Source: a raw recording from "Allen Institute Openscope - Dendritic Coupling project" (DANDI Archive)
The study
Awake head-fixed mice, free to run on a wheel, watch Gabor-patch sequences and natural movies whose patterns are violated in later sessions. A dual-beam two-photon mesoscope records two depths at once, to ask whether coupling between apical dendrites and cell bodies depends on how well visual input matches predictions.

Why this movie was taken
It is one recording of many, not chosen for what it shows, and may be uneventful. Female mouse 621603 (Rbp4-Cre;Camk2a-tTA;Ai93, 160 days), primary visual cortex; GCaMP6f in layer 5 pyramidal neurons, brighter when calcium rises with activity. Left: nominal depth 30 µm, aimed at apical dendrites. Right: 350 µm, aimed at cell bodies. A bright structure can ghost at the same spot in the other panel (crosstalk). Blank screen 0 to 9.8 s, then regular Gabor sequences without violations to 44.4 s (four 0.3 s images, then 0.3 s blank, every 1.5 s). Recorded mean running speed is 0 throughout. 160 frames, about 0.28 s apart, each averaging 3 raw frames (10.7 Hz), so single images are barely resolved in time. Motion-corrected and denoised by the authors; fixed contrast set separately per panel, gamma 0.7. Scale not recorded; view may be rotated or mirrored.

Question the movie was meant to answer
Does calcium activity in each plane change over time or with the stimulus, and how do the two planes compare?

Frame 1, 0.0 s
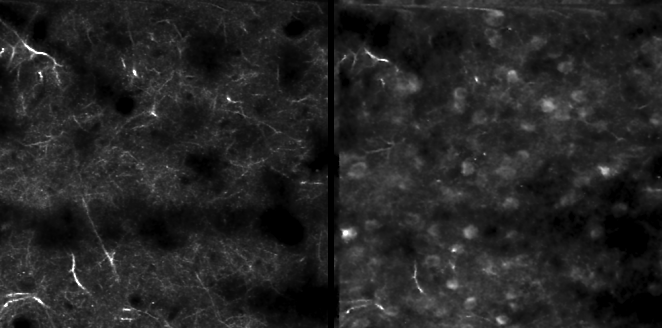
Layer 5 pyramidal neurons, the main output cells of visual cortex, are seen here at two levels of their tree. In the shallow plane, fine apical tuft branches form a dense mesh with a few thick, bright dendrites; in the deep plane lie round cell bodies, some with a dimmer centre because GCaMP6f is largely kept out of the nucleus. Dark gaps in both planes are probably blood vessels, or their shadows, which carry no indicator.

In other work, feedforward input arrives largely on basal and perisomatic dendrites while the tuft receives much of the feedback from higher areas. Somatic spikes can travel up the apical trunk, and tuft calcium spikes can drive bursts at the soma. Comparing the planes asks how tightly these compartments act together, here during predictable Gabor sequences before any violation.

For now the screen is blank and the mouse is still. Most somata are dim, and a few are bright and compact, but one frame cannot separate ongoing firing from high expression or chronically raised calcium. The brightest tuft dendrites recur at matching positions among the somata, as expected for crosstalk, so those shared shapes are not evidence of coupling.

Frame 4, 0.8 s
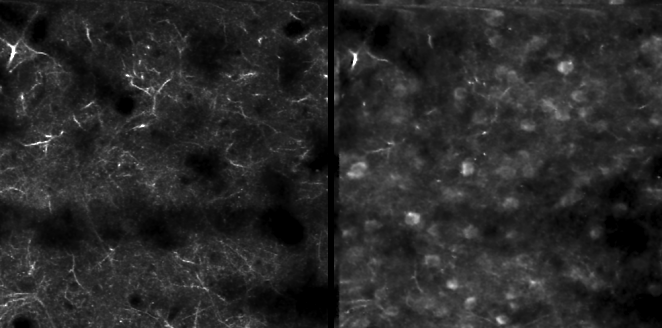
Layer 5 neurons are firing spontaneously, with no image on the screen and the animal still. In the deep plane, one soma near the edge jumps in brightness within a single frame and is fading by 0.8 s, while a neighbour that started bright dims. Two other somata light up by the end. Fast rises with slower falls fit brief spike bursts reported by GCaMP6f. Some of the compact bright cells noted at the start were therefore active, not just strongly expressing.

The tufts also turn over: several initially bright dendrites fade, a thick one near the corner brightens, and at 0.8 s many scattered branches rise together, including a forked arbor whose arms light up at once. That suggests back-propagating spikes or tuft calcium spikes spreading through whole arbors, probably in several neurons. The surrounding mesh stays put, so a focus shift is less likely. Somata and tufts brighten at about the same time, but no soma can be matched to its tuft, and the branch shapes in the deep plane are probably crosstalk.

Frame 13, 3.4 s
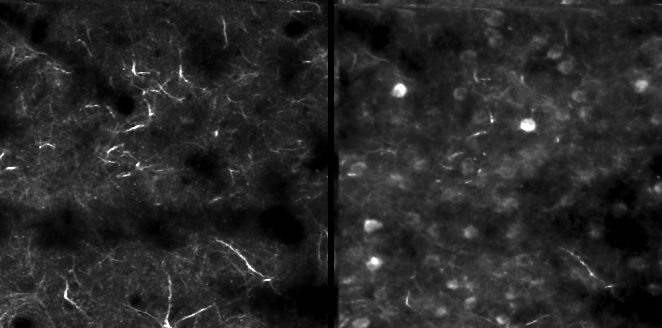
Layer 5 neurons keep taking turns firing with no image on the screen, so this turnover is internally driven and sets the baseline for judging later Gabor responses. Two somata that were active at 0.8 s fade at different times, one by 1.7 s and the other by 2.2 s. A third, only faintly raised at 1.7 s, is bright at 2.2 and 2.5 s and nearly back to rest by 3.4 s, as expected after a short burst. Two more then become the brightest cells in the plane between 2.8 and 3.4 s. Most neighbours stay dim, so activity is sparse rather than a population-wide wave.

The tufts change partners too. The thick corner dendrite fades by 2.2 s as a group of branches lights up elsewhere; one long dendrite there stays bright to 3.4 s while its neighbours dim. That probably reflects repeated spikes or a prolonged dendritic calcium event. Its copy among the somata is probably crosstalk, so compartment coupling remains unresolved.

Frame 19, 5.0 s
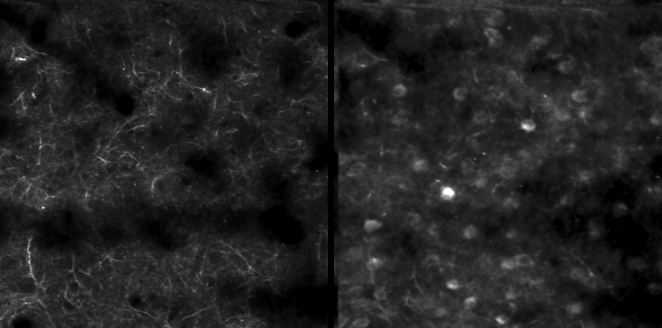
Layer 5 activity builds to a brief cluster of firing and then subsides in both compartments, still with a blank screen. As one of the two brightest somata from 3.4 s starts to fade, three others rise between 3.6 and 3.9 s. The most central goes from faint to very bright in about 0.5 s and stays bright to 5.0 s, suggesting repeated spikes rather than one short burst. Most of the others dim over about a second, in keeping with calcium clearance and slow GCaMP6f decay once firing stops.

In the tufts, activity passes from the long dendrite and the central branches to another group by 4.2 s, then to a separate beaded dendrite by 4.5 s. By 5.0 s most branches have dimmed. This shared lull probably reflects a drop in network drive during quiet wakefulness, which could quiet both planes without direct soma-tuft coupling. The branch shapes among the somata fade with their tuft counterparts, which strengthens the crosstalk reading.

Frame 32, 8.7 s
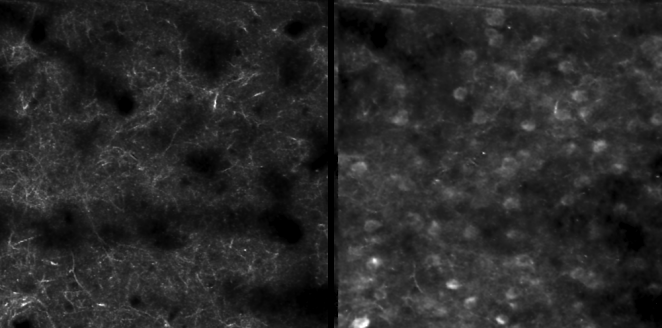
Layer 5 neurons pass through a quiet spell and then re-engage together across both planes, again with a blank screen. The central soma decays to a faint level over about a second, as expected once spiking stops. One neighbour flares briefly at 5.6 s, and by 6.7 s the tufts are mostly a dim mesh. A single soma then fires at 7.5 s as a short, thick dendrite starts to brighten. By 8.1 s several distant somata and separate tuft branches, one of them V-shaped, are bright at once. Most have dimmed by 8.7 s, while some fine tuft mesh stays raised.

This spread across distant cells probably reflects a spontaneous rise in network drive or arousal, though running speed cannot reveal arousal in a still animal. Shared drive could activate both planes without direct coupling, and the short dendrite and V shape recur among the somata as likely crosstalk. One soma rises at 5.6 s and again at 8.1 s, so it fires repeatedly; two compact cells near the edge barely change, favouring high expression or sustained calcium there.

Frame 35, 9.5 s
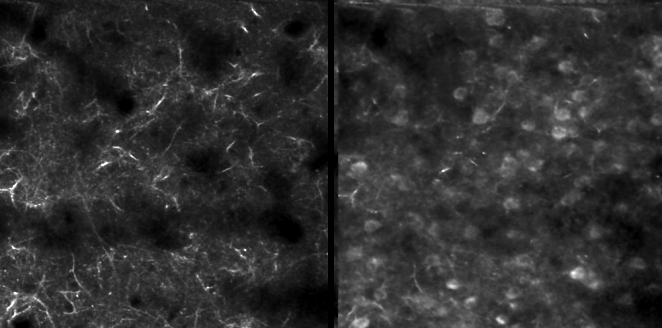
Layer 5 neurons enter another wave of spontaneous activity, reaching more tuft branches than at 8.7 s. The screen is still blank, so Gabor input cannot be the cause, and this calcium may carry over into the first images. In the tufts, a thick branched dendrite at the edge goes from faint to bright between 8.9 and 9.2 s, and its arms rise together. That fits a back-propagating burst or a dendritic calcium spike spreading through one arbor. By 9.5 s many separate branches have joined, while the short dendrite bright at 8.7 s has faded.

Somata take turns: one flares at 8.9 s and is fading by 9.2 s, two near the middle follow, and two others rise at 9.2 s and brighten further by 9.5 s, probably with continued spiking. Far fewer somata than branches light up, but each tuft has many branches and may belong to a soma outside the view, so this need not mean independent tuft activity. The branched arbor reappears dimly among the somata, probably as crosstalk.

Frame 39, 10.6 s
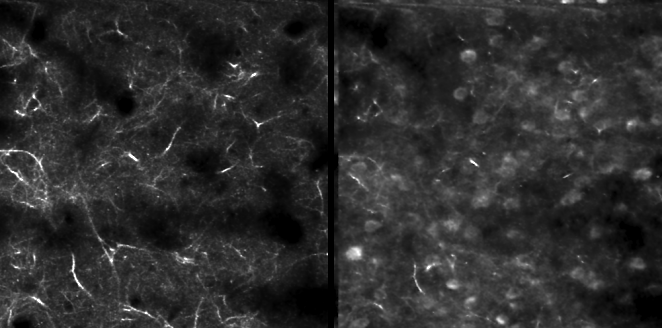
Layer 5 tufts carry a rise that began before the images into the first Gabor sequence, reaching their strongest activity so far, while somata keep swapping partners. The share of the tuft plane occupied by bright branches grows from about 0.3% at 8.7 s to 2.5% at 9.8 s, the moment the sequence starts, then stays near 2.6% to 10.6 s. Because most of that climb precedes the images, internal drive must have started it; visual input could help sustain it, but one onset cannot show that.

One soma near the edge is already rising at 9.8 s, peaks at 10.1 to 10.3 s and is fading by 10.6 s, so a purely visual trigger is doubtful there too. Another soma and two at the plane's margin brighten only at 10.1 s, a delay compatible with an onset response. Meanwhile a central pair that was active at 9.5 to 9.8 s fades.

In the tufts, the branched arbor from 9.5 s gives way to a neighbouring curved dendrite by 10.1 s. A long forked dendrite then strengthens through 10.6 s, with both arms rising together, probably as calcium influx spreads through one arbor. Several of these branches recur among the somata as likely crosstalk.

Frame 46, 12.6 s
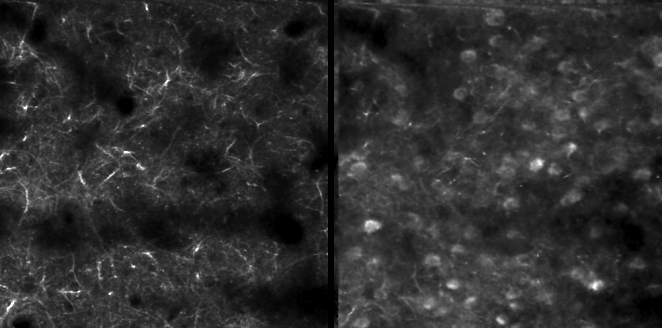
Layer 5 neurons keep rotating through brief bursts as the second Gabor sequence begins at about 11.3 s, and the two planes now peak at different times. The long forked dendrite and other bright tuft branches hold to 11.2 s, then mostly dim by 11.7 s, leaving a faint mesh by 12.3 s. Just as they fade, two neighbouring somata go from dim to very bright between 11.2 and 11.7 s, then decline together. By 12.6 s a third cell beside them and others farther away brighten, while a new set of tuft branches appears.

The pair's timing would suit an image response, but both were dim at 10.6 s, a comparable point in the first sequence where they are still bright in the second. They are therefore not reliably locked to the cycle so far; shared local input or coincidence could explain the pairing. Their firing during the tuft lull does not demonstrate uncoupling, since their own tufts are unidentified and spikes may reach fine branches only weakly.

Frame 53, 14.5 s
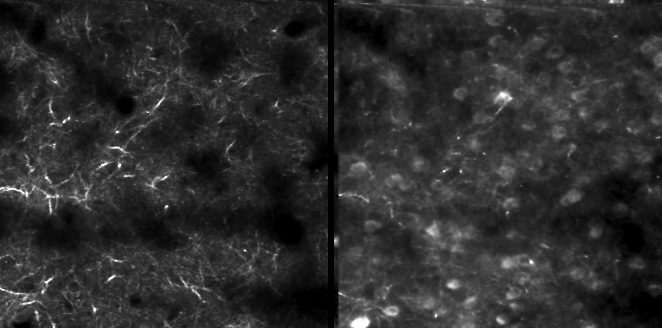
Layer 5 neurons go through two activity bursts separated by a partial lull, recruiting largely different cells and branches each time. As the third sequence starts near 12.8 s, the soma that was brightest at 12.6 s decays. Two others rise and peak by 13.1 s along with many tuft branches, in one of the strongest tuft bursts so far. One fades within about a second, but a triangular soma stays raised to 14.5 s, probably through continued spiking or slow calcium clearance.

Bright tuft branches cover only about half as much area by 14.0 s. A branched arbor then lights along several arms at 14.2 s and strengthens by 14.5 s, suggesting calcium influx through one tree. Its rise starts close to or before the fourth sequence, near 14.3 s, weakening a simple onset explanation. Two distant somata also flare by 14.5 s, but the pair from 13.1 s does not repeat at this similar phase; unreliable responses or different preferred images could explain that. The process seeming to leave one of these somata matches a shallow dendrite, so it is probably crosstalk rather than that cell's own dendrite.

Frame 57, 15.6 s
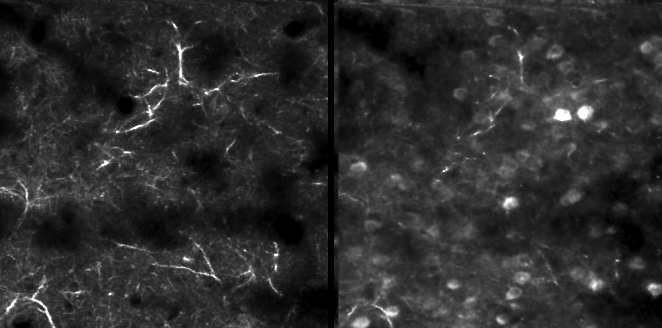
Layer 5 tufts pass through a short lull and then join a concerted burst across both compartments, again with new partners. The arbor active at 14.5 s dims by 15.1 s, but the somata do not all follow: the one with an apparent process peaks near 14.8 s and is only partly down by 15.1 s, while two cells near the plane's corner stay bright to about 15.4 s, probably through continued spiking. Between 15.1 and 15.4 s a trunk-like dendrite and several forked branches brighten together. Long branches in a separate territory join by 15.6 s, suggesting that several arbors are recruited. Over the same frames two neighbouring somata and a third, more distant one brighten steeply and are still climbing at 15.6 s, probably from repeated spikes.

The near-simultaneous rise fits backpropagation, dendritic spikes or shared drive, and 0.28 s frames cannot order them. It comes around the fourth image, but at that phase of the third sequence the tufts were subsiding, so cycle locking is still unsupported.

The soma with an apparent process fades while that process persists, strengthening the crosstalk reading.

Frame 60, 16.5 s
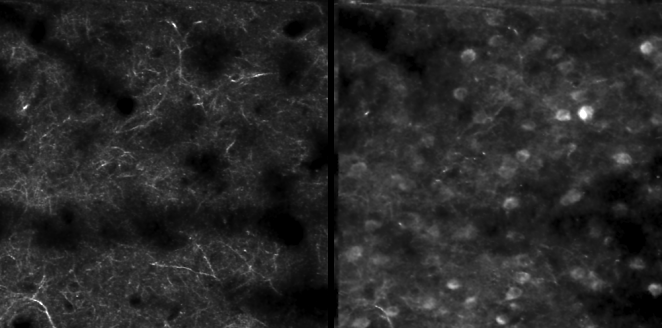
Layer 5 neurons come down from the concerted burst, and calcium in the tufts falls faster than in some somata. The trunk-like dendrite and the forked branches near it are still bright at 15.9 s but faint by 16.2 s. The corner dendrite and the two converging long branches outlast them, then weaken by 16.5 s. Thin dendrites often clear calcium quickly because of their large surface-to-volume ratio, though branch firing may simply have stopped sooner. Of the bright neighbouring somata, one fades clearly while the other stays intense, so the two share a rise but not a decay. The second probably kept spiking.

Other somata fire in sequence: one peaks at 15.9 s, another at 16.2 s, and two distant cells brighten at 16.5 s. The fifth sequence begins near 15.8 s, as the tufts subside, and these staggered rises show no common onset response. A small new tuft spot at 16.5 s has a matching copy among the somata, probably crosstalk.

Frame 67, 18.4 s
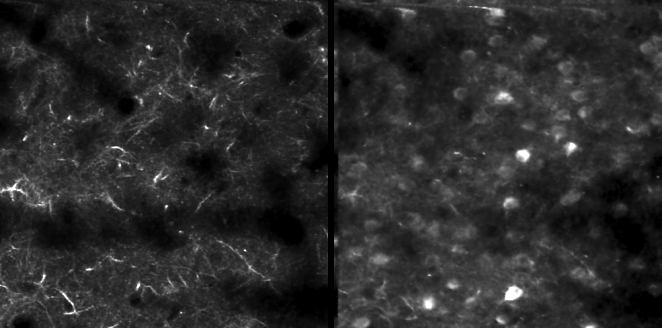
Layer 5 neurons fall into a quiet spell in the tufts and then launch a burst that is broad among somata, with tufts joining over about half a second. The soma that outlasted its neighbour at 16.5 s decays. At 16.8 s a soma near the edge flares, together with at least two distant cells, and it fades by 17.3 s; the tufts are then only a dim mesh, so this group fires with little visible tuft calcium. By 17.9 s a central soma and one at the plane's margin are bright, while most tuft branches are still dim. At 18.2 s a large soma brightens steeply and many scattered branches light up. A star-shaped arbor and another soma join by 18.4 s. The tuft part stays smaller than the bursts at 13.1 and 15.6 s.

Some somata thus lead the main tuft rise, which would suit backpropagation, but unmatched cells recruited in sequence by shared drive would look the same. The burst falls within the sixth sequence, which began near 17.3 s, at a phase similar to the fourth sequence's burst. The fifth was quiet then, so reliable cycle locking remains unsupported. The star's faint copy among the somata is probably crosstalk.

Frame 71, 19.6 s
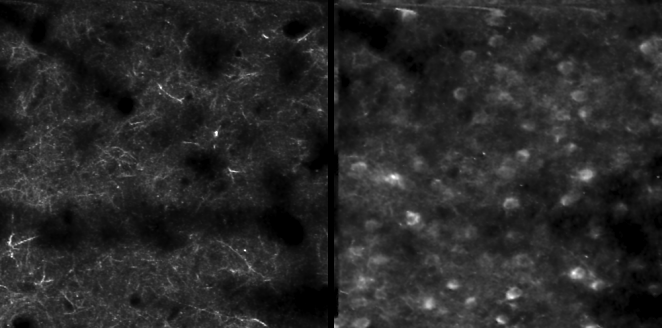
Layer 5 neurons wind down from the broad burst and hand activity to a smaller, mostly different group. The large soma bright at 18.4 s declines steadily through 19.6 s, and the central one falls mainly by 19.0 s. Their dimmer nuclei show again as cytoplasmic calcium drops. The star-shaped arbor and most scattered branches fade by 19.0 s, but a long dendrite peaks at 18.7 to 19.0 s and another at the plane's margin lights at 19.0 s, so some arbors are recruited late. The first one's copy among the somata follows the same time course, consistent with crosstalk.

One soma starts rising at 18.7 s, before the seventh sequence near 18.8 s, and stays raised. A ring-shaped soma follows at 19.3 s, and at least two more are bright by 19.6 s while the tufts stay mostly dim. This falls at a phase similar to the sixth sequence's burst, so weak population modulation is possible, but the changed membership gives no sign of reliable cell-by-cell locking.

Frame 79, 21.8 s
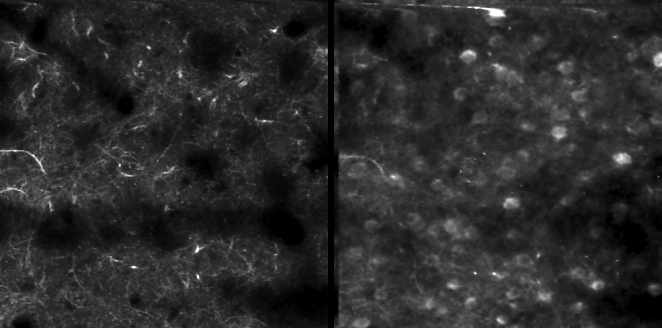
Layer 5 neurons let one group of somata fall silent, pass through a sparse phase, then begin another distributed burst. Most cells active at 19.6 s dim by 20.4 s, but a central soma, already slightly raised, becomes intense by then. It declines only gradually to 21.8 s, probably because lingering spikes slow its recovery.

In the tufts, a long curved dendrite and a cluster of nearby branches brighten together by 20.9 s. The cluster fades by 21.5 s while the curved dendrite persists, so they may belong to different arbors or clear calcium differently. Its deep copy appears to run into a soma, but the matching shape and timing favour crosstalk over a real trunk.

Two somata are rising by 21.5 s, and they and at least two others are bright at 21.8 s, alongside scattered tuft branches. Because the rise precedes the ninth sequence, near 21.8 s, that onset cannot have started it. It resembles the late-phase bursts of sequences four and six, but chance recurrence remains plausible.

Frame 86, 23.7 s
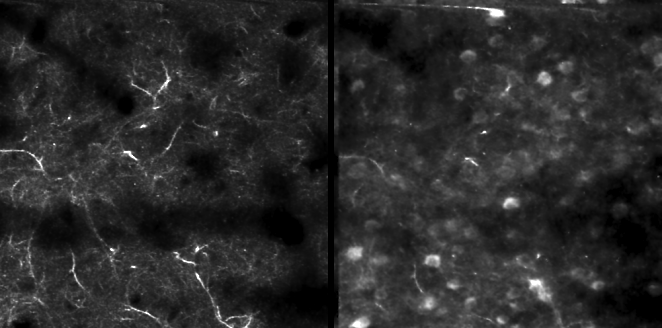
Layer 5 neurons let the previous burst die away and then start another, with somata leading into a broad tuft activation. Two somata bright at 21.8 s dim by 22.3 s, and the tufts are mostly mesh by 22.9 s. A central soma stays raised throughout, suggesting continued spiking or poor calcium clearance. A square soma becomes intense between 22.3 and 22.9 s, while most branches are still quiet. The curved dendrite, nearly silent by 22.9 s, then re-brightens from 23.2 s, so this arbor is active repeatedly. By 23.7 s a Y-shaped arbor and a long dendrite with a forked end are bright, probably through calcium influx spreading along several trees.

Late in the burst a broad body with an apparent process flares in the deep plane. The body is too bright and too wide to be a copy of the shallow dendrite, and it flared in the same place at 1.1 to 1.7 s while that dendrite stayed dim, so it is a real soma. Its process matches the long shallow dendrite in shape and timing and is probably crosstalk. If that dendrite belongs to this cell, it does not join every burst.

The tuft rise begins around the tenth sequence's onset, near 23.3 s, but the tufts were subsiding after the ninth's, so locking remains unsupported.

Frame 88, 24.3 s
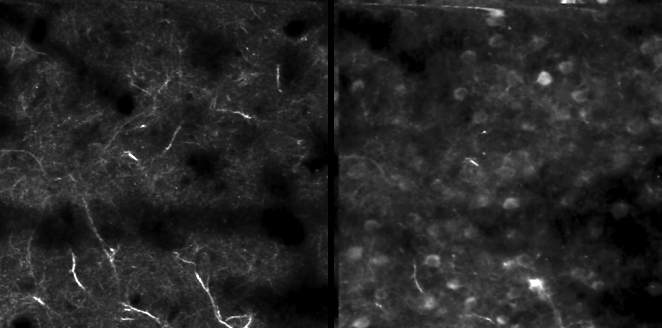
Layer 5 neurons wind down much of the somatic burst within about 0.6 s, while the tufts pass activity to new branches, so the planes again part in time. The square soma, the long-raised central one and one near the edge all dim steadily, and darker nuclei reappear in some as cytoplasmic calcium clears. One soma elsewhere goes the other way, brightening by 24.0 s and holding, so the decline is not uniform.

In the tufts, the Y-shaped arbor and an edge dendrite fade, while a straight trunk-like dendrite and several separate branches strengthen by 24.0 s. Two more light at 24.3 s, probably different arbors recruited late. The long forked dendrite keeps its fork bright as its opposite end dims, suggesting local differences in calcium clearance or two overlapping branches.

A curved branch shape among the somata brightens with its tuft counterpart as the square soma beside it fades, favouring crosstalk. The soma near the forked dendrite's deep copy stays close to its peak to 24.3 s, in step with that dendrite. They could be one neuron, but one shared burst cannot show it.

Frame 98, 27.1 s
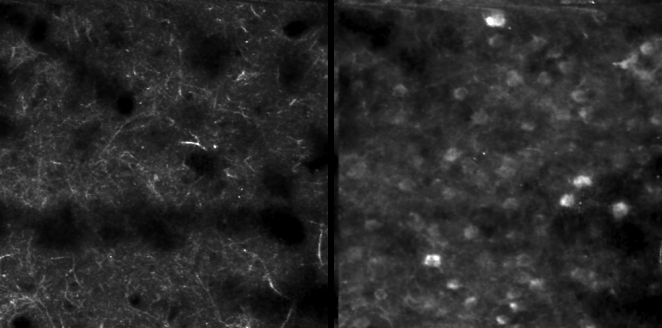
Layer 5 neurons fall quiet through most of the eleventh sequence (onset near 24.8 s), then start a burst led by somata. Most somata from 24.3 s dim by 24.9 s, while the forked dendrite and the broad soma near its deep copy fade more slowly together. One long tuft dendrite lights at 25.1 s and subsides by 26.3 s, so isolated arbors stay active during the lull.

By 26.3 s, near the twelfth onset, the soma that had held bright at 24.0 to 24.3 s re-brightens and another begins a climb that continues to 26.5 s. By 27.1 s the first has faded, but two neighbours, a marginal soma and the square soma are intense. The square cell is therefore firing again. Tufts show only a few bright branches, suggesting that this spiking evokes little visible tuft calcium, or that these cells' tufts lie elsewhere. The eleventh sequence was quiet at this phase, so locking remains unsupported.

A process near the deep plane's edge lacks a clear bright shallow match at 27.1 s, so it may be a real deep dendrite.

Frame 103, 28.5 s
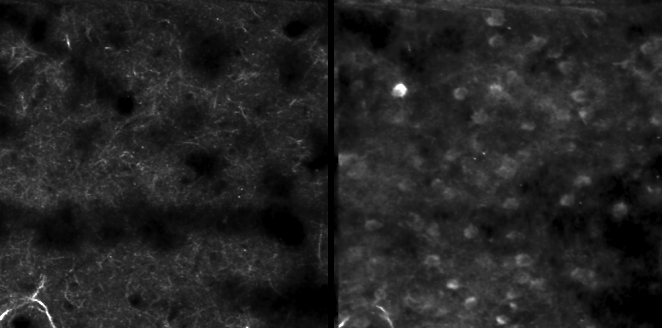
Layer 5 neurons let the somatic burst collapse until one cell dominates, while the tufts hand activity between separate arbors. The square soma, the neighbouring pair and the marginal cell all fade steadily, as expected once spiking stops. One soma joins late, brightening at 27.4 to 27.7 s and declining by 27.9 s. Another is rising by 27.7 s, just before the thirteenth onset near 27.8 s. It stays intense to 28.5 s, probably through continued spiking, but its early start argues against that onset as the trigger.

In the tufts, a curved arbor at the margin peaks by 27.7 s alongside several long dendrites, and most have faded by 28.2 s. A thick corner dendrite then lights in one limb at 28.2 s and across its fork by 28.5 s, so calcium influx probably spreads or strengthens through that arbor. Its deep copy rises in step, consistent with crosstalk.

The deep process noted at 27.1 s fades with the soma beside it and still lacks a shallow match, strengthening the case for a real dendrite.

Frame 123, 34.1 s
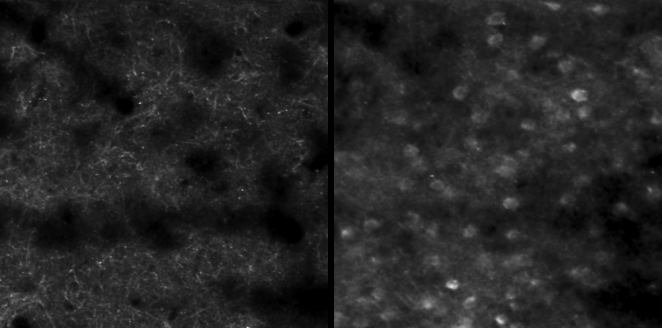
Layer 5 neurons now fire as a few separate cells, while the tufts settle into a long, though not unbroken, quiet stretch. The thick corner dendrite collapses by 29.3 s together with its deep copy, and the dominant soma decays more slowly. One group of shallow branches is bright at 30.4 and 31.3 s, then fades by 32.1 s. Over the same moments one central soma and a few cells near the margins brighten.

By 33.2 s another soma flares intensely from near rest and has largely recovered by 34.1 s, while the tufts remain mostly mesh. Its spiking probably leaves little calcium in the visible branches, or its tuft lies elsewhere. A branched deep structure near the edge brightens with it and has no bright shallow match, so it is probably a real deep dendrite or cell. Beside that soma, a process rises and falls with a matching shallow branch while its neighbouring cell body stays dim, again favouring crosstalk.

From about 30 s the resting pattern of somata itself changes without sliding sideways: some cells vanish and others appear. The tissue is probably moving slowly in depth, so a soma lost or gained here need not have changed its firing. Different cells lead across sequences fourteen to seventeen, giving no sign of reliable locking.

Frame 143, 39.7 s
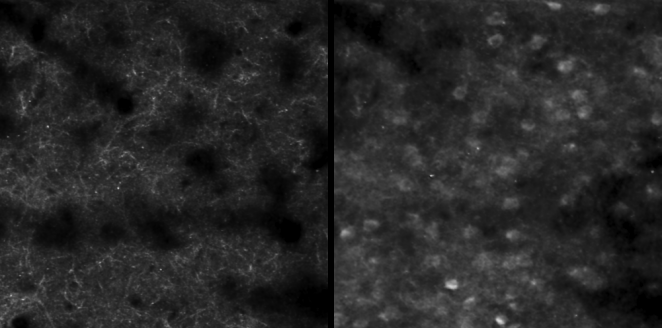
Layer 5 neurons produce one small somatic burst and then return to very sparse firing, even though the Gabor sequences continue. By 36.0 s a central soma has become intense, while a ring-shaped neighbour, a cell near the top and another toward the side margin brighten too. The central cell has lost most of that signal by 36.9 s, suggesting brief spiking; the cell near the top peaks slightly later. Afterwards one soma flashes for about a frame at 38.0 s and one at the opposite margin flares at 38.5 to 38.8 s.

In the tufts, isolated branches light at 34.9, 36.0 and 37.1 s, and one near the top returns at 37.7 s. By 39.7 s mostly mesh remains, without whole arbors active, about as quiet as near 30 s. Lower network drive or arousal, or adaptation to the repeated images, could explain this. The deep plane now shows a partly different set of somata than before 30 s, probably from a slow shift in depth, so cell-by-cell comparison with earlier bursts is unsafe. The burst is absent at a similar phase of the next sequence, at 37.7 s, so locking remains unsupported. Two compact somata stay bright throughout, again favouring high expression or sustained calcium.

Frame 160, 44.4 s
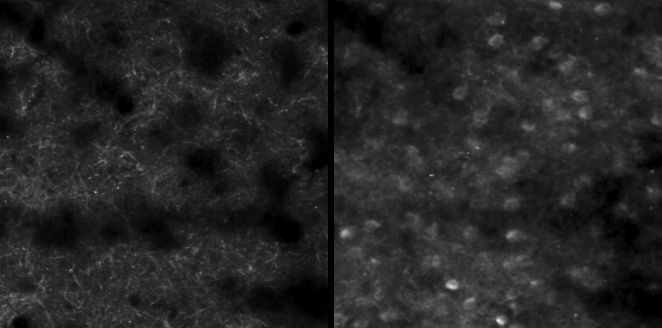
Layer 5 neurons keep firing sparsely as the Gabor sequences continue, with single somata active against nearly silent tufts. A ring-shaped soma rises by 41.3 s and is intense at 41.6 to 41.9 s, when calcium briefly masks its dimmer nucleus. It has lost most of that signal by 42.7 s, probably after a short burst. A more distant soma brightens about half as much, peaks at the same moment and is nearly back by 41.9 s, so the two may share some input.

The ring cell is already raised around one sequence onset, near 41.3 s, and does not fire again at a similar phase by 43.6 s, so image locking remains unsupported. A soma at the margin, the one that flared at 38.5 s, flares again at 43.6 s as a few short tuft branches light near the opposite margin; both have largely faded by 44.4 s. Their distance makes one shared neuron unlikely, so coincidence or common drive fits better.

Overall, activity in both planes changes strongly over time, but soma-tuft coupling remains unresolved without matched cells, and the depth shift since about 30 s limits comparison of late with early activity.

